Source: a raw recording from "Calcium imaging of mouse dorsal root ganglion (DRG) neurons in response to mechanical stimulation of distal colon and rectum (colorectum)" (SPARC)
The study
The authors image dorsal root ganglia (DRGs) ex vivo, still connected to the distal colon and rectum, to find which neurons respond to mechanical and chemical stimulation of the gut and in which ganglia they lie.

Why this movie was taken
It is one of many recordings made to survey responses across ganglia, animals and stimuli; nobody chose it for what it shows. It films the L6 DRG of a female mouse (17.5 weeks, zymosan group). VGLUT2 sensory neurons express GCaMP6f (brighter when calcium rises). The stimulus, read from the file name, is fluid flow along the colorectal lining (mucosal shear); its onset is not recorded. Only a small share of the neurons serve the colon. Top: widefield fluorescence, reduced in size. Bottom: the same field, aligned, showing each spot's rise over baseline relative to its surroundings (black none, white 4%), lightly smoothed. It hides field-wide changes; focus shifts, movement or debris can light it up, and rings or crescents are probably dust. 175 frames, about 35 s (timing estimated from this mouse's other recordings), one frame in 12 kept, so brief events can be missed. Scale unknown.

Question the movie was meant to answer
Do any neurons in this ganglion change their calcium signal during mucosal shear, and if so which and when?

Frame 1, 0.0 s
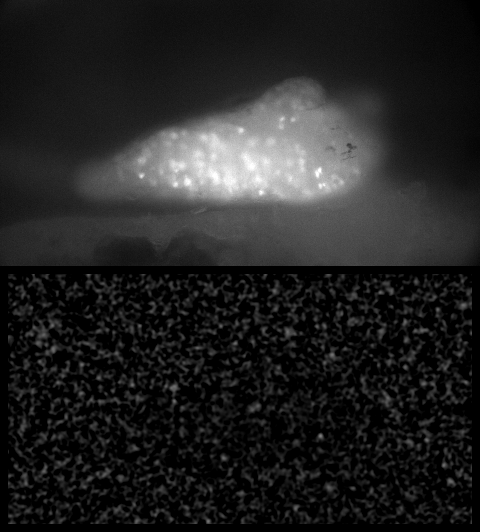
The L6 dorsal root ganglion holds the cell bodies of sensory neurons, and its VGLUT2 neurons carry GCaMP6f. Each neuron has a single axon that splits, one branch running to the periphery and the other to the spinal cord. In mice, colorectal afferents in L6 travel mainly through the pelvic nerve, and some have endings in or near the mucosa. Flow along the lining should deform those endings and open mechanosensitive channels. If spikes follow and invade the soma, voltage-gated channels admit calcium and GCaMP6f brightens, typically rising within a fraction of a second and decaying over a second or so after a short burst. Zymosan is used in other work to inflame and sensitize the gut, so thresholds may be lowered here. Most of these neurons serve skin, muscle or other organs and should stay silent.

For now the ganglion appears to be at rest. Many round somata glow over a diffuse haze from deeper, out-of-focus cells, and a few stand out sharply. That steady brightness probably reflects reporter level, depth or resting calcium, and does not by itself show firing. The rise map has similar weak speckle inside and outside the ganglion; a faint spot near the brightest cluster is too weak to call a response.

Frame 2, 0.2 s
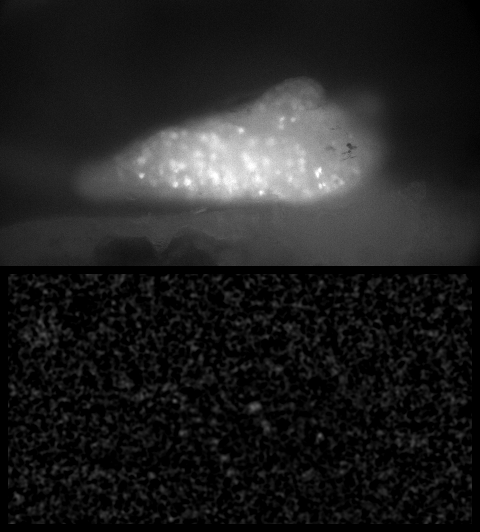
Most of the ganglion stays quiet, but one or two neurons near its middle may hold slightly more calcium than at baseline. A soma-sized patch there was barely above the speckle at 0.0 s. It now stands out in the same place, partly because the surrounding noise has dropped, and a fainter patch lies beside it. The rise is only about 1–2%, and no soma visibly brightens in the raw fluorescence, so this is a candidate rather than a response. If real, it could be a few spikes or ongoing low-rate firing, diluted by haze from cells above and below. Since flow onset is unknown, it cannot be tied to shear.

The small spot at the brightest cluster also persists without clear growth. Those somata have sharp, high-contrast edges, so a slight shift could produce it as easily as calcium entry. A true burst should climb well above this level over the next few tenths of a second.

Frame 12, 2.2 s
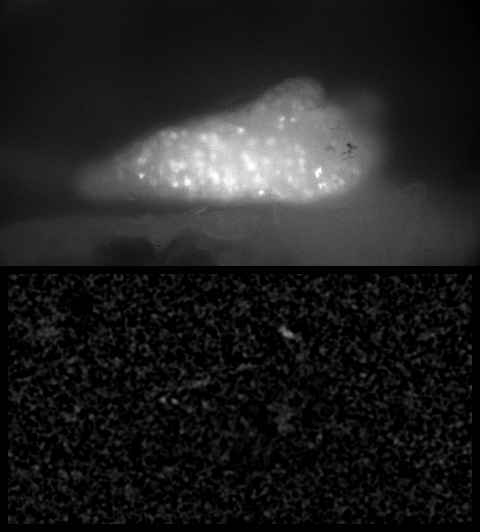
Most neurons stay quiet, and the two central candidates now look less like firing cells. The first patch held until about 1.0 s and then faded. Its neighbour grew by 0.6 s, weakened after about 1.6 s and is gone from that spot by 2.0 s. A sharp soma at the base of the upper lobe also rises by about 1% near 0.8 and 1.4–1.6 s. Brief bursts could give that timing, with calcium entering each soma and then being pumped out or taken up by organelles. However, the second patch was irregular and bordered by a dark area, and at 2.2 s a faint haze lies to one side while its old position is dark.

A spot just beyond the upper lobe, where no somata lie, strengthens in the same steps. The ganglion itself stays almost perfectly still, so a tissue shift cannot explain this joint change. Something out of focus, perhaps loose tissue or debris swaying in the bath, is a better guess. No neuron has shown a convincing response.

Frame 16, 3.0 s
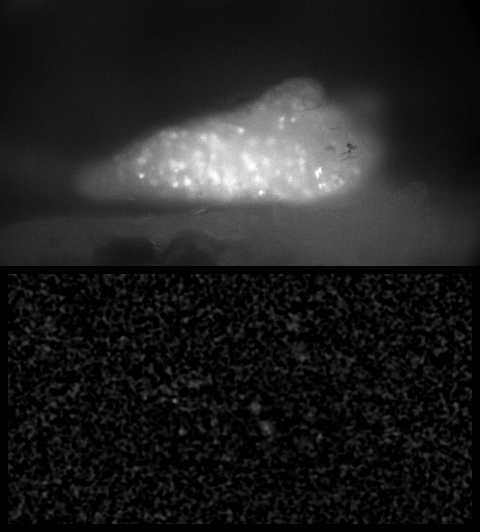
Most of the ganglion remains quiet, but two small patches near its middle have brightened again, so the question of central candidates is not closed. The haze beside them broke up between 2.4 and 2.6 s. One patch then appeared and held to 3.0 s, while the other strengthened mainly between 2.8 and 3.0 s. Two neurons beginning to fire at slightly different times could look like this, as calcium entry through voltage-gated channels raises GCaMP6f fluorescence in each soma.

However, the rise is still only about 1–2%, and no soma visibly brightens in the raw fluorescence. The second patch also emerges from an area that was darker than its surroundings until 2.4 s, just as the neighbouring haze disappears, and the bright spot outside the ganglion fades over the same steps, by 2.8 s. The ganglion does not move measurably in this interval, so an out-of-focus object shifting back fits this exchange better than tissue movement does. A steady, soma-shaped rise would favour calcium; further wandering would not.

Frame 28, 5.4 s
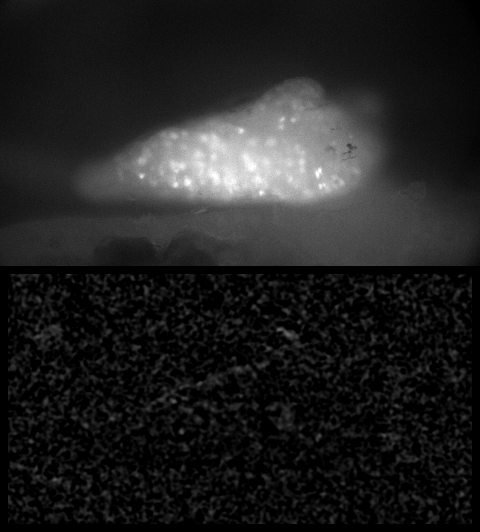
Most neurons stay quiet, and the central patches now look more like a moving disturbance over the ganglion than two firing cells. They persist, unevenly, to about 4.2 s, then join into an elongated band by 4.6 s with a dark zone beside it. By 5.0 s mainly one irregular patch remains. At 5.4 s a faint haze lies to one side, its old position is dark, and the raw somata are unchanged. Calcium in a firing neuron should rise and decay within one fixed soma outline; this signal changes shape and wanders, as it did around 2.2 s. Weak firing underneath cannot be excluded.

The brightest signal, a crescent at 4.6–4.8 s, lies just outside the upper lobe and peaks with the band while the ganglion is still motionless, so both probably come from something out of focus rather than from tissue movement. At 5.2 s the ganglion makes its first real shift, by about a twentieth of a soma's width, together with the tissue below it. The thin line along its upper border at 5.4 s marks that shift. No neuron has yet shown a convincing response.

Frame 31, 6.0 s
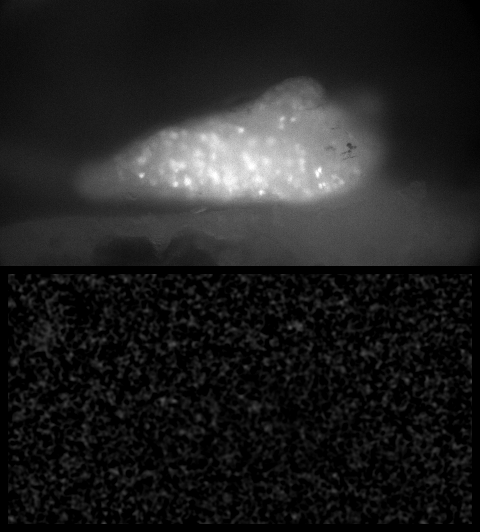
The ganglion returns to near-uniform quiet, and the way the central patch ends makes a calcium response in that spot less likely. The haze lasts to 5.6 s, when a compact brighter spot appears at its edge. By 5.8 s the haze is gone and only the small spot remains, next to a dark area; by 6.0 s both have sunk into the speckle. A soma that had filled with calcium would be expected to dim within a fixed outline, usually over several tenths of a second or more as pumps and organelles clear the ion, rather than vanish mostly within one 0.2 s step.

The line along the ganglion's upper border also fades over this interval, and the crescent beside the upper lobe weakens. That shared timing hints at tissue settling back toward its baseline position, though drifting material could contribute. The raw somata are unchanged, so no neuron shows a convincing response so far. Weak or brief firing could still be missed.

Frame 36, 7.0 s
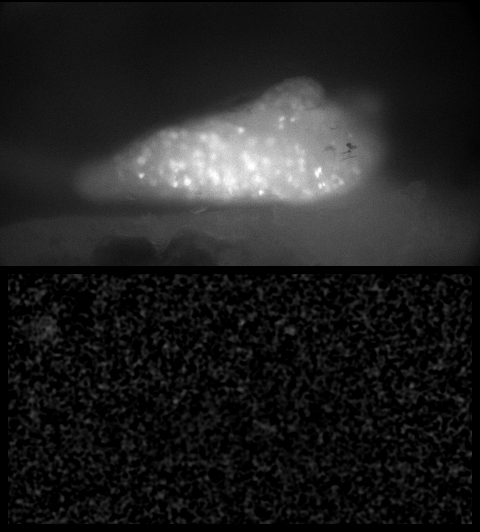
The ganglion's neurons stay mostly quiet while the whole preparation suddenly moves. After reversing its small earlier shift, the field jumps at 6.2–6.4 s by up to about a quarter of a soma's width, then stays partly displaced and unsteady. The recording was already aligned, which hides most of this apart from the thin line along the ganglion's upper border at 6.4 s. Flow starting in the attached gut could jolt the tissue this way, and in two other shear recordings of this ganglion the field also jumps at about 6 s, so shear probably begins here. No soma brightens with the jump.

Two small central patches reappear at 6.2 s, and a third, fainter one joins them at 6.4 s. They keep roughly the same positions to 6.6 s and have nearly sunk into the speckle by 7.0 s. Brief calcium entry could look like this, but the rise is only about 1%, and similar patches came and went while the tissue was still. The most lasting rise lies in dark background away from the ganglion, so it cannot come from a neuron in it. No neuron shows a convincing response.

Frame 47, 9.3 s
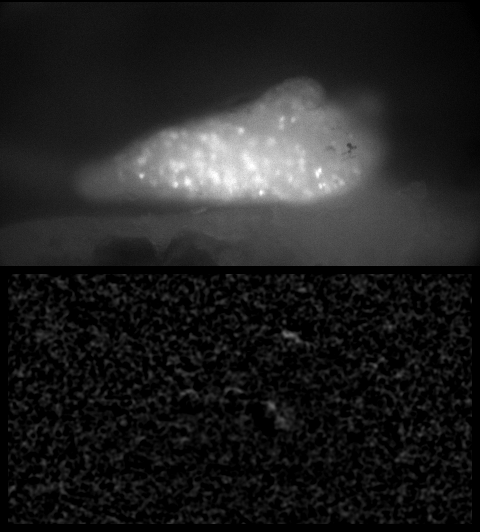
Most neurons stay quiet while the whole preparation keeps trembling, and the central signal changes in a way that calcium entering somata would not. Two small patches appear at 7.4 s, sink into the speckle by 8.0 s, and return at 8.4–8.6 s together with a spot just beyond the upper lobe, where no somata lie. Both fade by 9.1 s. At 9.3 s both are back but displaced: two patches with haze beside a dark zone in the middle, and a streak by the lobe. A firing neuron should not leave a neighbouring area dimmer than baseline, and it could not shift a signal outside the ganglion.

Somata and surface marks also soften most at 9.3 s, so the focal plane slips then, and short arcs appear near the ganglion's upper border. The trembling is real, but similar paired changes occurred while the tissue was still, so an out-of-focus object swaying over the preparation is my better guess for the patches. No raw soma brightens, so no neuron shows a convincing response. The rise in the dark background fades.

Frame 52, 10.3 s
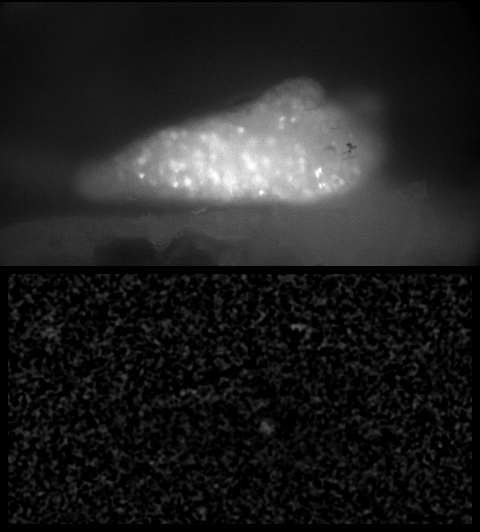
Most neurons stay quiet, and the central disturbance now reverses in a way that calcium in one soma would not easily produce. The small patch seen at 9.3 s sharpens at 9.5 s, weakens with its neighbouring haze by 9.7 s, and is lost in the speckle at 9.9 s. A new faint patch then appears at 10.1 s and strengthens by 10.3 s, roughly where the dark zone had been. Material above the tissue swinging back and forth could turn a dim area bright this way.

The streak at the upper lobe's edge follows the same timing: it almost vanishes by 9.7 s and returns, displaced, at 10.1–10.3 s. The ganglion still trembles, and surface marks regain their sharpness by 10.3 s, but neither follows the rhythm of the paired signals, so shared ganglion movement is not a good explanation for them. A weak response in a neuron at the new patch remains possible, but no raw soma visibly brightens.

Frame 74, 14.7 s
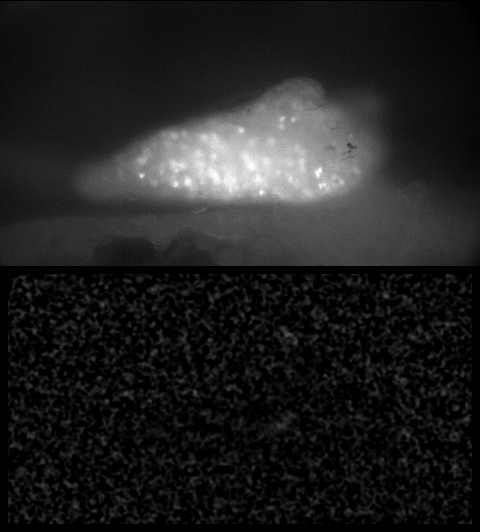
Most neurons stay quiet, and the middle of the ganglion keeps changing in step with a place outside it, which argues against firing. The central patch of 10.3 s is replaced by a fainter, displaced one at 11.1 s. At 11.3–11.5 s a bright crescent appears beside the upper lobe and a small central patch joins it, and both are nearly lost by 11.7 s. At 12.3–12.5 s they return more strongly, each with a dark partner: the crescent rises over 2%, the patch about 1%. Calcium entering a soma would not dim the tissue next to it, but an object changing position would leave exactly such pairs.

The crescent drops by 12.7 s, and the patch outlasts it to about 13.1 s. A weak spot then lingers near the lobe, and a faint elongated haze is back in the middle at 14.7 s. The trembling of the preparation has eased by now while the paired signals have not, so nudging of the ganglion is unlikely to cause them. No raw soma brightens, so there is still no convincing response; weak firing could be hidden beneath.

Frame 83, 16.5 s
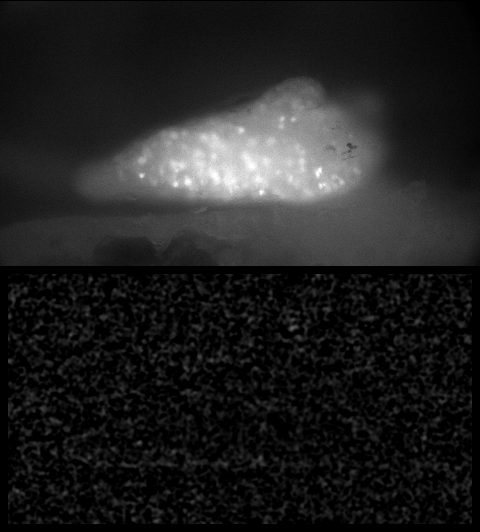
Most neurons stay quiet, and the central patch again changes shape unlike calcium filling one soma. The faint haze of 14.7 s breaks into two adjoining patches beside a dark zone at 14.9 s, while the spot just beyond the upper lobe, outside the somata, brightens with them and peaks at 15.1 s. The patches become a weak band at 15.3 s that by 15.7–15.9 s is brightest at its opposite end. It is barely visible at 16.1 s and gone at 16.5 s, and the lobe spot weakens but persists. That joint start again points to something lying over the preparation.

The ganglion's edges give a separate clue. A short line lies along the upper border from about 15.3 to 16.1 s, and at 16.5 s a faint line follows the lower border instead. The ganglion does move slightly one way, most at 15.7–15.9 s, and then back, and its surface marks soften and sharpen again over the same time. The patch had already formed before this excursion. No raw soma brightens, so there is still no convincing response.

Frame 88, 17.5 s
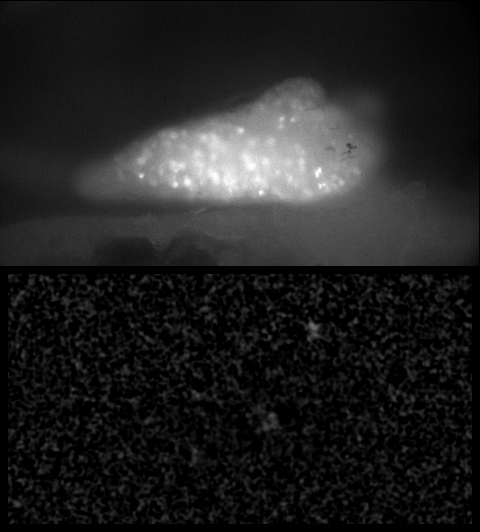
Most neurons stay quiet, and a new rise in the middle of the ganglion still falls short of a calcium response. A faint patch appears there at 16.7 s, fades by 16.9 s and is lost in the speckle through 17.3 s, then a slightly stronger, soma-sized patch comes up at nearly the same place at 17.5 s. Calcium entering a neuron during a short burst could rise within that 0.2 s step, and the return to one place keeps weak firing possible.

However, a spot just beyond the upper lobe, where no somata lie, brightens at the same step, displaced from the one that faded after 16.7 s. A neuron could not produce that shared onset. The ganglion moves only slightly between 16.7 and 17.5 s, and surface marks soften a little at the end, so a focus change may contribute, but an object changing position over the preparation, as at 12.5 s, fits better. No raw soma visibly brightens; a patch that now held its outline and decayed smoothly would favour calcium.

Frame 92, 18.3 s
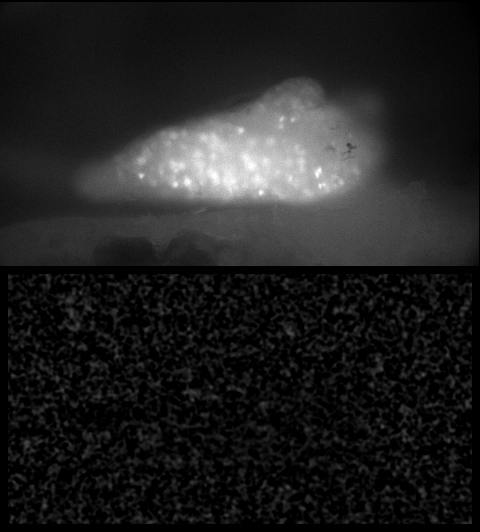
Most neurons stay quiet, and the central patch passes only part of the test I set at 17.5 s. It strengthens at 17.7 s, keeps nearly the same place at 17.9 s while dimming, is almost gone by 18.1 s and lost by 18.3 s. A neuron firing a few spikes could rise this way, and in other work on this kind of preparation GCaMP6f separated single spikes at up to 4 per second (PMC6513768), so the quick fall alone does not rule firing out.

Its company argues more strongly against it. A smaller spot nearer the lower border appears and fades with it, a dark zone lies beside it at 17.7 s, and the signal beyond the upper lobe, where no somata lie, stretches, breaks up and disappears over the same steps. An object shifting over the preparation would link the patch with the signal outside. Two neurons firing together remains possible, but the rise is only about 1–2%, below the 3% that work required for a spike-evoked signal, and no raw soma brightens, so there is still no convincing response.

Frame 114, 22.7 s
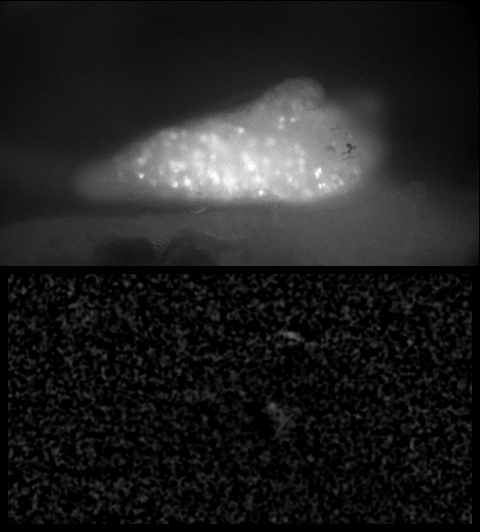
Most neurons stay quiet, and the paired signals in the middle of the ganglion and beyond its upper lobe recur several times, with no clear calcium response in any soma. A crescent by the lobe brightens from 18.9 to 19.5 s, by over 2.5% at its peak, beside a weaker central patch. By 19.7 s the crescent has faded while the patch has strengthened, so the patch lags slightly. A displaced haze flickers at 20.3 s, patch and lobe spot come back at 20.9–21.1 s, and a lobe spot shows alone at 21.5–21.7 s. Both are back at 22.7 s.

The returning patch is the most telling evidence. Its dark zone has moved to the opposite side, and the patch now partly covers tissue that was dark at 19.7 s, while the lobe signal has also changed position. A soma filling with calcium would brighten within one outline, whereas an object swinging between two positions would reverse like this. The preparation moves little compared with its jump at 6.2–6.4 s. No raw soma visibly brightens; weak firing could still be hidden.

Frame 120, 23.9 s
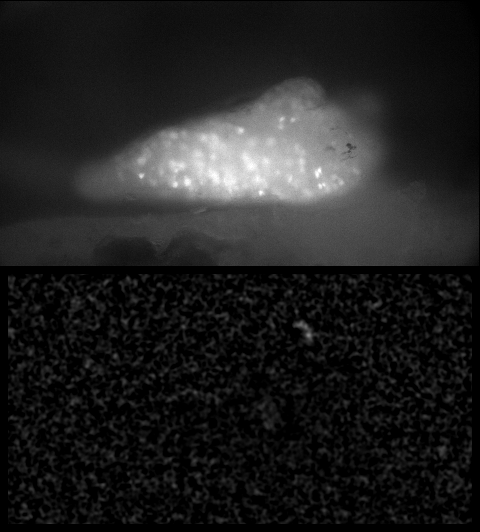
Most neurons stay quiet, and the middle of the ganglion again looks like something shifting over the tissue rather than a soma filling with calcium. Inside the central patch, a compact spot strengthens to nearly 2% at 22.9 s, holds its place while dimming at 23.1 s, and dissolves into faint haze by 23.3 s. That brief, fixed rise is what a few spikes in one neuron could produce, so weak firing stays possible. But the dark zone beside it persists to about 23.5 s, and by 23.9 s a faint haze partly covers that area while the opposite side is now dim. This is a second reversal like the one at 22.7 s, which calcium in one soma does not explain.

The crescent by the upper lobe, where no somata lie, peaks with the spot at 22.9 s and fades with it, then returns abruptly at 23.9 s in its other position. The place outside and the place inside the ganglion therefore switch together, as parts of one swaying object might. No raw soma brightens, so there is still no convincing response.

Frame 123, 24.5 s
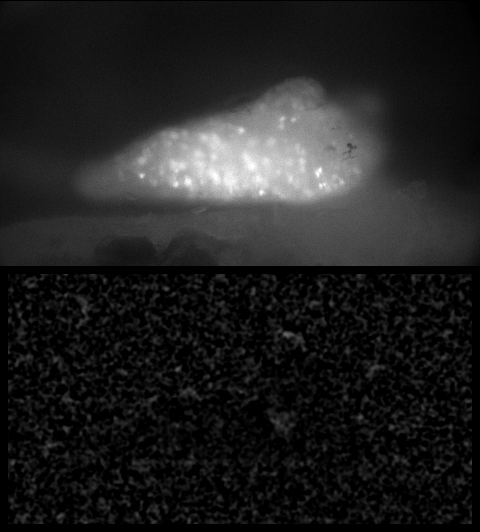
Most neurons stay quiet, and the central patch again moves in a way that calcium within one soma would not. A compact spot strengthens there at 24.1 s with a dark zone beside it, then keeps nearly the same place at 24.3 s, which weak firing could also produce. By 24.5 s, however, the patch has shifted partly into that dark zone and its opposite side has dimmed, a third reversal like those at 22.7 and 23.9 s.

The crescent beyond the upper lobe also gains a dark partner at 24.1 s, collapses by 24.3 s and is displaced at 24.5 s, so it reverses together with the patch. Fixed dust in the light path would stay put when the ganglion lies elsewhere in the field, but in other recordings of this ganglion both signals are displaced along with it. The source therefore probably belongs to the preparation, perhaps a loose strand of tissue moving in the bath. No raw soma visibly brightens, so there is still no convincing response.

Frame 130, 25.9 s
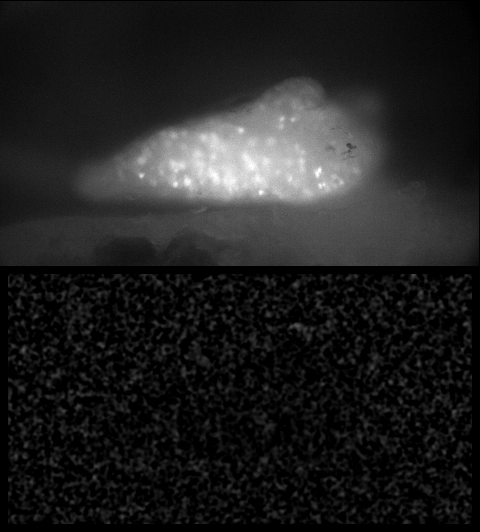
Most neurons stay quiet, and this disturbance in the middle of the ganglion comes and goes over about a second, close to the time a short burst would take to load a soma with calcium and clear it. The patch strengthens at 24.7 s, and a compact spot stands out at one corner by 24.9 s with a rise of nearly 2%, so weak firing there cannot be excluded.

Its shape argues against firing as the main cause. By 25.3 s it has become a short band, and the dark zone has swung from its side to beneath it, partly over tissue that was bright at 24.9 s. Calcium removal should return a soma toward baseline, not leave part of it darker. The streak beyond the upper lobe, where no somata lie, also peaks around 24.7 s and is nearly lost by 25.3 s, as one object shifting over both places would allow.

By 25.9 s the middle is near baseline and only a faint trace has returned near the lobe. No raw soma visibly brightens, so there is still no convincing response.

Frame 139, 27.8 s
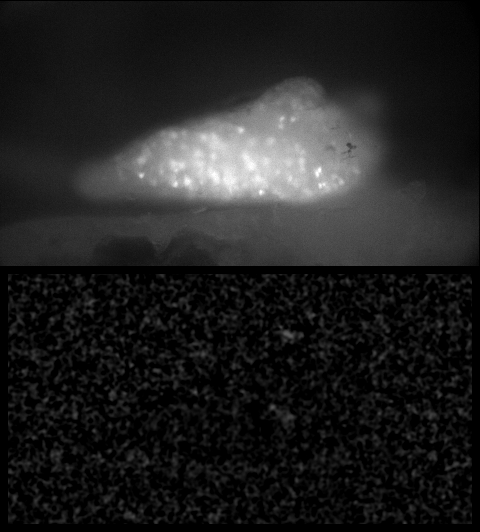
Most neurons stay quiet, and a central episode that looks calcium-like on its own turns out to follow a familiar sequence. The patch emerges at 26.1 s, strengthens by 26.6 s, becomes compact and round by 27.0 s with a rise of about 1.5%, and dims at 27.2 s before nearly vanishing at 27.4 s. It holds roughly one place for about a second, as a soma would if a short burst let calcium in and pumps and organelles then cleared it, so weak firing in one neuron cannot be excluded.

Still, a crescent just beyond the upper lobe, where no somata lie, rises with it at 26.1 s, peaks at 26.6 s and fades first. The patch likewise outlasted the crescent around 4.8, 12.7 and 19.7 s, at nearly the same place. A dark zone borders the patch at 26.6–27.0 s, and by 27.8 s a weaker, elongated patch has returned toward that side as the lobe signal also reappears in its other position. One swaying object explains this repeated sequence better than a burst. No raw soma visibly brightens, so there is still no convincing response.

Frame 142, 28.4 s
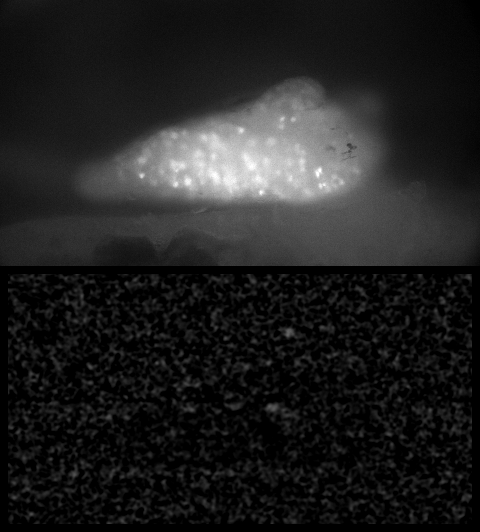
Neurons stay quiet as the whole preparation suddenly shifts. Between 28.0 and 28.2 s the field jumps by about a quarter of a soma's width, opposite in direction to the jump at 6.2–6.4 s, and overshoots its starting position. Somata and surface marks regain sharpness at the same step, and a faint arc appears elsewhere in the ganglion. Flow stopping in the attached gut could release the tissue this way, and another shear recording of this ganglion jumps at nearly the same time. The shear period is therefore probably over. No soma visibly brightens or dims with it.

The central disturbance continues across the jump. The elongated patch strengthens at 28.0 s and peaks at 28.2 s, brightest at one end; by 28.4 s mainly a compact spot remains there, close to a round, moderately bright soma. A few spikes in that neuron remain possible, but a dark zone opens beneath the patch, which calcium entry would not cause, and the signal beyond the upper lobe persists beside it. There is still no convincing response.

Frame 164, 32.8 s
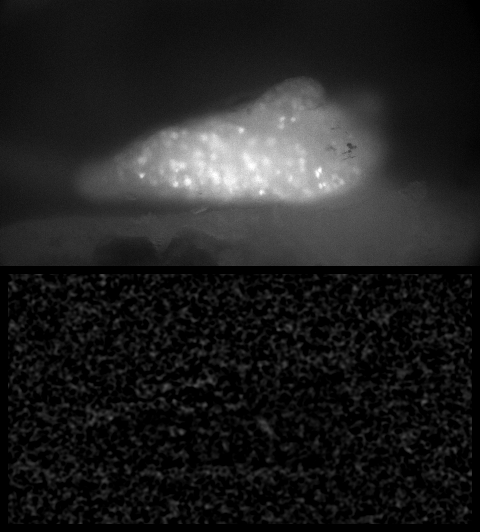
Most neurons stay quiet, and the central signal and the one just beyond the upper lobe, where no somata lie, keep coming and going although the preparation is now nearly still. Both are present at 28.4 and 29.2 s, nearly lost at 29.8 s, back at 30.6 s and still visible at 31.4 s. By 32.0 s the middle is dark and only a faint streak remains near the lobe. Since the probable shear period has ended and the trembling has largely stopped, neither flow nor tissue movement is needed for this pairing.

The compact spot at 30.6 s is the strongest central rise so far, about 2%, and it returns to nearly the same place, as one soma firing twice would. But a dark zone lies beside it, and by 32.8 s a faint streak lies roughly in that zone, another reversal that calcium entry would not cause. The faint lines along the ganglion's borders reflect its new resting position since 28.2 s. No raw soma brightens, so there is still no convincing response.

